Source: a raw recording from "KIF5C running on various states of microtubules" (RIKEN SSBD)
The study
Cell-free experiments ask how binding of the motor kinesin-1 (KIF5C) affects the lattice spacing of GDP microtubules. Despite the project title, the fluorescence clips are not motility assays.

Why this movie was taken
It is the first of four successive acquisitions of one field, not independent replicates, made around the washout of monomeric KIF5C (K351) from a flow chamber. The clips show either microtubule speckles or the motor; this one shows the speckles and is labelled as before washout. When KIF5C was introduced is not recorded and may fall within the clip. Grey is DY-647 on sparsely labelled microtubules, grown from DY-647-labelled seeds anchored to the glass by biotin-avidin; bright short segments are inferred to be seeds. Kinesin is not visible in this channel. Imaging is inferred to be TIRF. Single panel, 512 x 512 pixels, 0.06 µm per pixel (about 31 µm across). 21 frames, about 5 s apart, 0 to 98.9 s, 50 ms exposures. The stage visited other positions between frames and frames are not registered, so whole-field shifts may be stage error. Frames are lightly smoothed, with one fixed contrast (gamma 0.65) for this clip. KIF5C concentration, nucleotide, protein species and microtubule polarity are unknown.

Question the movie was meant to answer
Do the positions of, or distances between, marks along the microtubules change during this pre-washout period, or stay the same?

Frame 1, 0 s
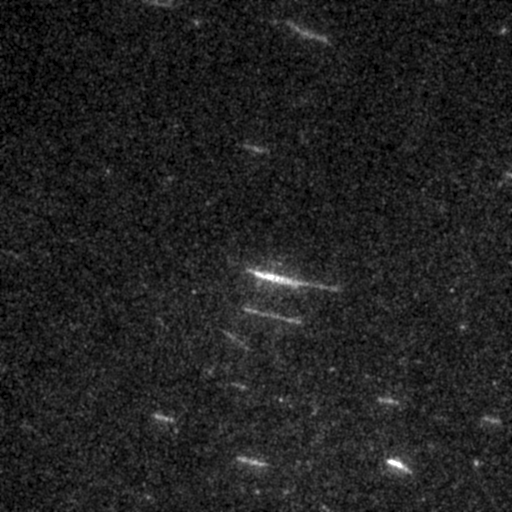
This is a reconstituted system of microtubules held to the glass through biotinylated seeds. Each microtubule is a tube of αβ-tubulin dimers stacked head to tail. In other work, GTP hydrolysis after assembly leaves a slightly compacted GDP lattice, and kinesin-1 heads bound to it can lengthen the dimer repeat by roughly 1-2%. K351 is monomeric and so unsuited to processive walking, but it can still bind the lattice and perhaps reshape it. Sparse labelled dimers built into the wall serve as fixed marks: if the lattice expands, marks should spread apart, with those farthest from the anchored seed moving most. Over 5 µm, a 1-2% change is only about 0.05-0.1 µm, one or two camera pixels.

At the start, several bright segments 1-2 µm long are probably seeds. The longest filament, about 6 µm, has a bright stretch continuing into a dimmer, sparsely labelled one, probably seed and grown lattice. Most filaments lie roughly parallel, probably aligned by flow. Isolated puncta may be speckles on otherwise unseen lattice or tubulin stuck to the glass. Kinesin is invisible here, so whether it is already bound, and whether this lattice is compact or expanded, cannot be told from one frame.

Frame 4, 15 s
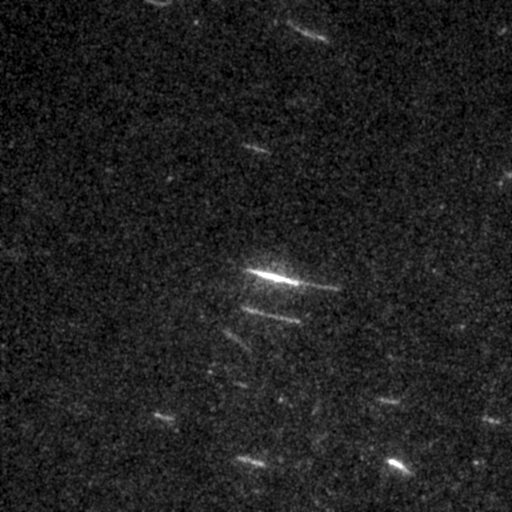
The microtubules hold their length and position over these 15 s, with no resolvable spreading of the marks. On the longest filament both tips stay in register, and the filament just below it also keeps its ends. The junction between the bright stretch and the dimmer extension is a poor mark here: the half of the bright stretch next to it is blurred and dim at 0 s but sharp and bright at 15 s, so the junction seems to lie further out without either tip moving. This does not rule out lattice expansion: across an extension of about 2.5 µm, a 1-2% change would be only 0.025-0.05 µm, less than one camera pixel. The lattice may be unchanged, already expanded by bound K351, or changing too little to see.

The persistence of the dim extension is informative. In other work, uncapped GDP microtubules shrink by many micrometres per minute, so an unprotected extension could have vanished by now. If this is GDP lattice, something is probably stabilising it, such as a tip cap, the buffer or bound kinesin. The flicker of the bright stretch is local, because the seed lowest in the field stays steady. Part of it is probably loosely held and moving in height, or a second seed lies alongside it; tubulin exchange would be too slow.

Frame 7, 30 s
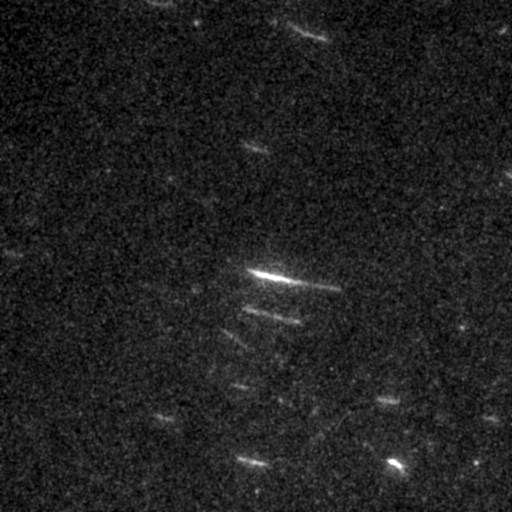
The anchored microtubules still show no resolvable stretching. The longest filament keeps both tips and the filament beside it keeps its ends, so a 1-2% expansion remains below what can be read here. The bright-to-dim junction still cannot serve as a mark, because the adjoining half of the bright stretch is blurred again and the junction appears further in than at 15 s, with the tips unmoved. The dim extension has now lasted 30 s, strengthening the case that this lattice is protected from disassembly.

Some lattice is probably only loosely held. A faint curved strand now leads toward a short segment in the lower part of the field, with a hint of a curved piece nearby at 20 s. It is most likely a sparsely labelled extension, held at its seed and moving in and out of the shallow TIRF field. Growth could also reveal new lattice, but its intermittent visibility favours motion. Microtubules have a persistence length of the order of millimetres in vitro (PMC4790857), so heat alone should barely bend a strand this short; flow or a defective wall may contribute. The oblique filament keeps its line, and only the visibility of its ends varies. Such changes at loose ends could mimic lengthening, so spacing along straight, flat lattice is the safer measure.

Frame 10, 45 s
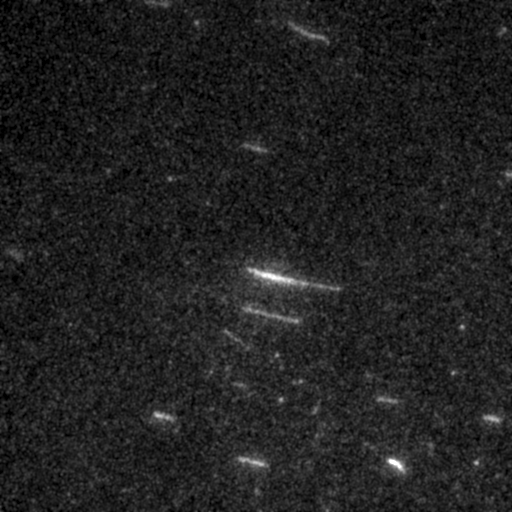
The best-held microtubules still show no resolvable stretching at 45 s: the longest filament keeps both tips, and its neighbour keeps its ends. The dim extension shows no shortening, so this lattice remains protected from disassembly. The bright stretch still switches between sharp and blurred, and at 45 s its inner half is broad and dim, so its junction with the extension is not yet a reliable mark. Bound K351 could contribute to the stability, but this channel cannot show it.

The loosely held lattice keeps moving. The curved strand, roughly 4 µm long, is already unrecognisable by 35 s. Shrinkage would need about 50 µm/min, faster than is typical for bare GDP microtubules in other work, so it more likely swung out of the TIRF field, though disassembly is not excluded. The uppermost filament changes its bend, with one end now hooked, as expected if that end is poorly attached. Some seeds brighten while others dim, arguing for local height differences rather than uniform bleaching. A few new puncta are probably labelled tubulin landing or mobile lattice entering the field; neither reports expansion.

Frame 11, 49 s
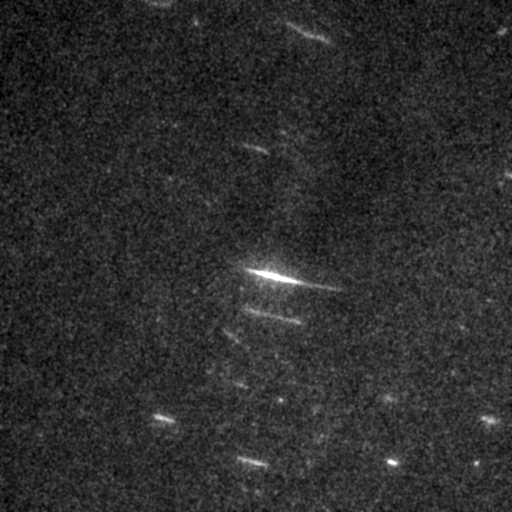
The microtubules' surroundings change abruptly between 45 and 49 s. Background fluorescence across the whole field, steady until now, jumps by more than a third in displayed brightness, while the firmly fixed seeds brighten little. Extra fluorescence from the solution or surface therefore fits better than stronger illumination, although a change in TIRF angle is not excluded. The simplest reading is that new solution has entered the chamber. It could be carrying K351, but nothing in this channel identifies what arrived.

Loosely held lattice responds in the same 5 s. One seed in the lower part of the field blurs into a diffuse spot, and the bent seed loses its tail and about half its signal, as if flow lifted or broke them; nearby seeds stay sharp. A new punctum lies beside the short seed in the upper field. The bright stretch of the longest filament, which had switched between sharp and blurred, becomes sharp and bright right up to its junction, probably because its loose inner part, or a second seed alongside, now lies flat on the glass. Its extension does not brighten.

The firmly held lattice does not stretch measurably: the longest filament keeps both tips, and its neighbour moves by less than a pixel, together with the field.

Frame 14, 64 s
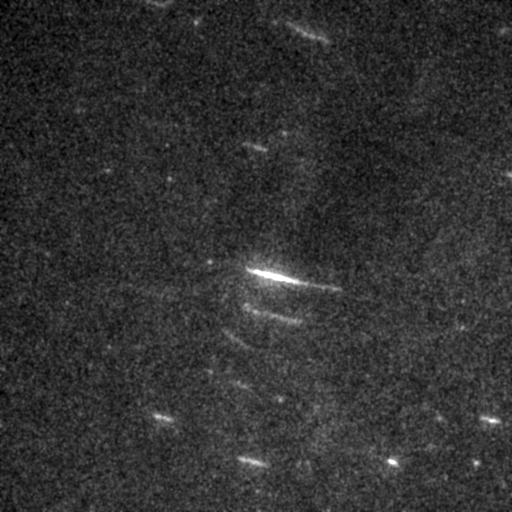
The firmly held lattice still shows no measurable spreading of its marks: the longest microtubule keeps both tips and, now that its bright stretch is steady, its bright-to-dim junction within about a pixel. Its extension has now lasted over a minute without shortening, so it remains protected from disassembly. The bright stretch stays sharp and intense for the full 15 s, so it has probably settled into a flatter position rather than flickered. Background fluorescence keeps climbing more slowly after the jump, as expected if fluorescent material is still arriving or collecting on the glass.

The clearest change is in attachment. The seed that had blurred at 49 s returns as a short segment at 54 s, then is absent at 59 and 64 s. It probably tilted on a weak tether and then detached or lifted beyond the TIRF field. The bent seed does not regain its tail, which favours breakage or a durable lift over a brief wobble. The seed near the field edge instead sharpens, presumably settling flat.

New puncta also stick. One appears between the edge seed and the vanishing seed at 54 s. Another is present by 59 s and persists about 2 µm beyond the longest filament's brighter end, roughly in line with it. It could mark unseen lattice there, or be tubulin stuck to glass. K351's state remains unknown.

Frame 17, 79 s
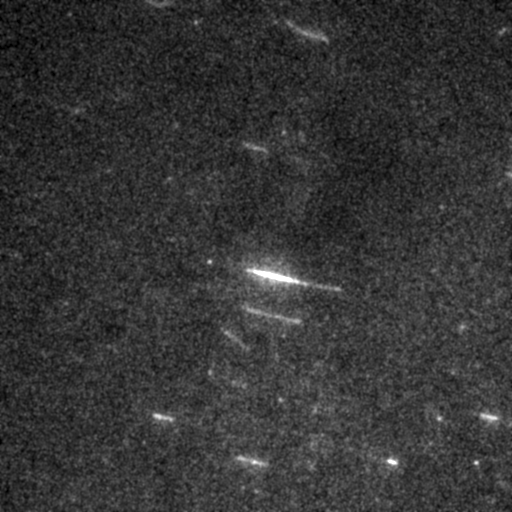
The firmly held lattice still neither spreads its marks measurably nor disassembles. The longest microtubule keeps both tips and its bright-to-dim junction to within a pixel or two, and its extension has now lasted 79 s. The punctum beyond its brighter end also keeps its distance, about 2.3 µm. That fits a mark on hidden lattice or tubulin stuck to glass, and even on lattice a 1-2% change over that span would be under a pixel.

What varies is how well each filament is held. The neighbouring filament's end nearer the punctum looks thick or hooked at 64 and 74 s but straight at 69 and 79 s. This reversal points to a flexing, poorly attached end rather than growth or loss. The oblique filament's faint far end comes and goes, probably moving in and out of the TIRF field, and the seed near the field edge shifts slightly sideways, not along its axis. The seed lost by 59 s has not clearly returned, which favours detachment.

A faint, fairly straight strand now lies beyond the short seed in the upper field, roughly in line with it. It is probably sparsely labelled lattice drawn down onto the glass, by flow or by something that makes it stick, though new growth is possible. K351 binding remains untested here.

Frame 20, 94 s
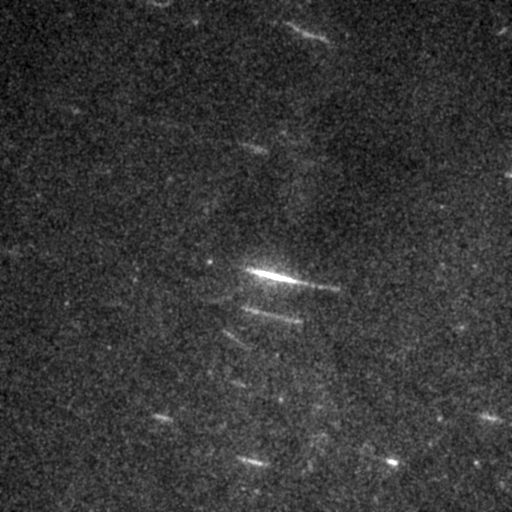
The firmly held lattice still shows no resolvable expansion or disassembly at 94 s. The longest microtubule keeps both tips, its bright-to-dim junction and its spacing to the punctum beyond its brighter end to within a pixel or two. Across its full length of nearly 6 µm, a 1-2% change would be only one or two pixels, so this argues against large stretching but not a small change or expansion already complete before the clip.

More loosely held lattice now lies close to the glass. A faint strand about 1.5-2 µm long appears near the neighbouring filament's end at 94 s, with weaker hints there from 84 s. It is probably a sparsely labelled, flexible extension entering the TIRF field, though growth is not excluded. The strand beyond the short upper seed persists, and a fainter straight one leads from the shortened bent seed, along the common direction of the filaments. Alignment of this kind suggests extensions laid down by flow or held by new contacts with the glass. The dim short segment below the oblique filament, present since the start, keeps its place and only varies in brightness, so it is a separate attached filament. The uppermost filament's end has straightened, as expected of a flexing, poorly attached end. None of this reports K351 binding.

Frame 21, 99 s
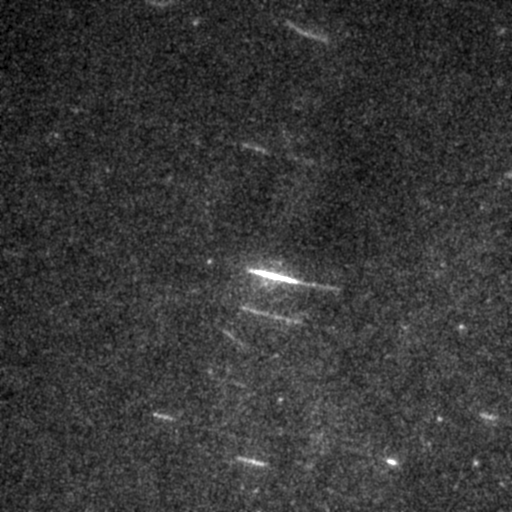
The firmly held lattice ends the clip with no resolvable expansion or disassembly. The longest microtubule keeps both tips, its bright-to-dim junction and its distance from the punctum to within a pixel or two.

The faint strand beside the neighbouring filament is largely gone after 5 s. That weakens growth as its explanation and favours flexible lattice dipping briefly into the TIRF field, although rapid shrinkage could also remove it. The strand beyond the short upper seed remains, so some extensions stay down while others lift. The oblique filament's far end and the dim segment below it fade and the uppermost filament bows smoothly, all consistent with weak attachment or height changes.

Over 99 s, then, tip spacing stays the same within about a pixel or two, even across the jump in background at 49 s. If that jump marks the arrival of K351, any expansion in the 50 s since is too small to see here. If it does not, K351 may be absent, or already bound with expansion complete. The motor channel and the post-washout clips would help separate these.

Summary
Anchored seeds hold these microtubules to the glass, and sparsely labelled tubulin in the wall serves as fixed marks. In other work, static kinesin-1 binding lengthens the GDP lattice by about 1-2% (reviewed in PMC10022682), which would spread such marks apart. Here the best-held microtubule, nearly 6 µm long, kept both tips within about a pixel or two from 0 to 99 s. Its dim extension never visibly shortened and is still there in the clip begun 18 min later. If it is GDP lattice, something protects it; it could instead be a more stable, dimly labelled seed.

The main event came between 45 and 49 s. Background fluorescence, flat until then, jumped by more than a third in displayed brightness and kept rising to the end, while well-attached seeds brightened little. This probably marks new solution entering the chamber, perhaps with K351, though a change in TIRF angle is not excluded. In the same 5 s one seed blurred, another lost its tail, and the long microtubule's bright stretch, unsteady before, became sharp and stayed so. The blurred seed returned at 54 s and was gone by 59 s. New puncta stuck to the glass between 49 and 59 s, and faint straight strands appeared beyond two seeds later in the clip. Earlier, a curved strand about 4 µm long was visible at 30 s and unrecognisable by 35 s.

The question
Tip positions and spacing stayed the same within about a pixel or two on firmly held lattice, so the movie answers the question partly. The frames at 0, 30, 49, 79 and 99 s show this on the longest microtubule. Its bright-to-dim junction is a usable mark only from 49 s, because the adjoining bright stretch was unsteady before. Its distance to the punctum beyond the brighter end, about 2.3 µm, held from 59 s onward, but that punctum may not belong to the lattice. The neighbouring filament measured about 3.65 µm before the jump and 3.71 µm after, but the difference came from its loose, hooking end while the other end stayed put, and a well-attached seed measured slightly shorter. Such differences are therefore within the measurement error. A 1-2% change over 6 µm is only one or two pixels, so large stretching is unlikely but a small change is not excluded. If K351 arrived at 49 s, no large response followed within 50 s. If it did not, it may be absent or already bound. The motor channel at 45-49 s, sub-pixel tracking and the post-washout clips are needed.

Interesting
1. The bent seed lost its tail at 49 s, shrinking from about 1.7 to 0.7 µm and losing half its signal. It is still short in the clip begun 18 min later, which favours breakage over brief lifting, though a tail held off the glass would look the same. The coincidence with the background jump suggests flow, or lattice strain from a newly bound protein. Confidence is moderate. Repeating the exchange with buffer alone, alternating TIRF with epifluorescence, would test it.

2. Sparsely labelled extensions seem to change how they lie. Before 49 s one strand was curved and fleeting; later, faint straight strands lay beyond the upper seed and the shortened bent seed, along the common filament direction. Flow could draw them down, or K351 could straighten or stick them. Confidence is low to moderate, since the strands are at the limit of visibility. Faster imaging with and without flow and K351 would help.

3. The uppermost filament keeps a bend throughout and in the clip begun 18 min later, with only its end flexing. Microtubules have a persistence length of the order of millimetres in vitro (PMC4790857), so heat alone should not hold such a bend; attachment at several points or a defective wall is more likely. Confidence is moderate. Electron microscopy would test it.

4. New puncta persist after landing, beside the upper seed from 49 s, near the former seed from 54 s, and beyond the long microtubule from 59 s. They may be stuck tubulin or lattice fragments brought in with new solution. Confidence in their persistence is good, in their identity low. Seed-free chambers would test this.

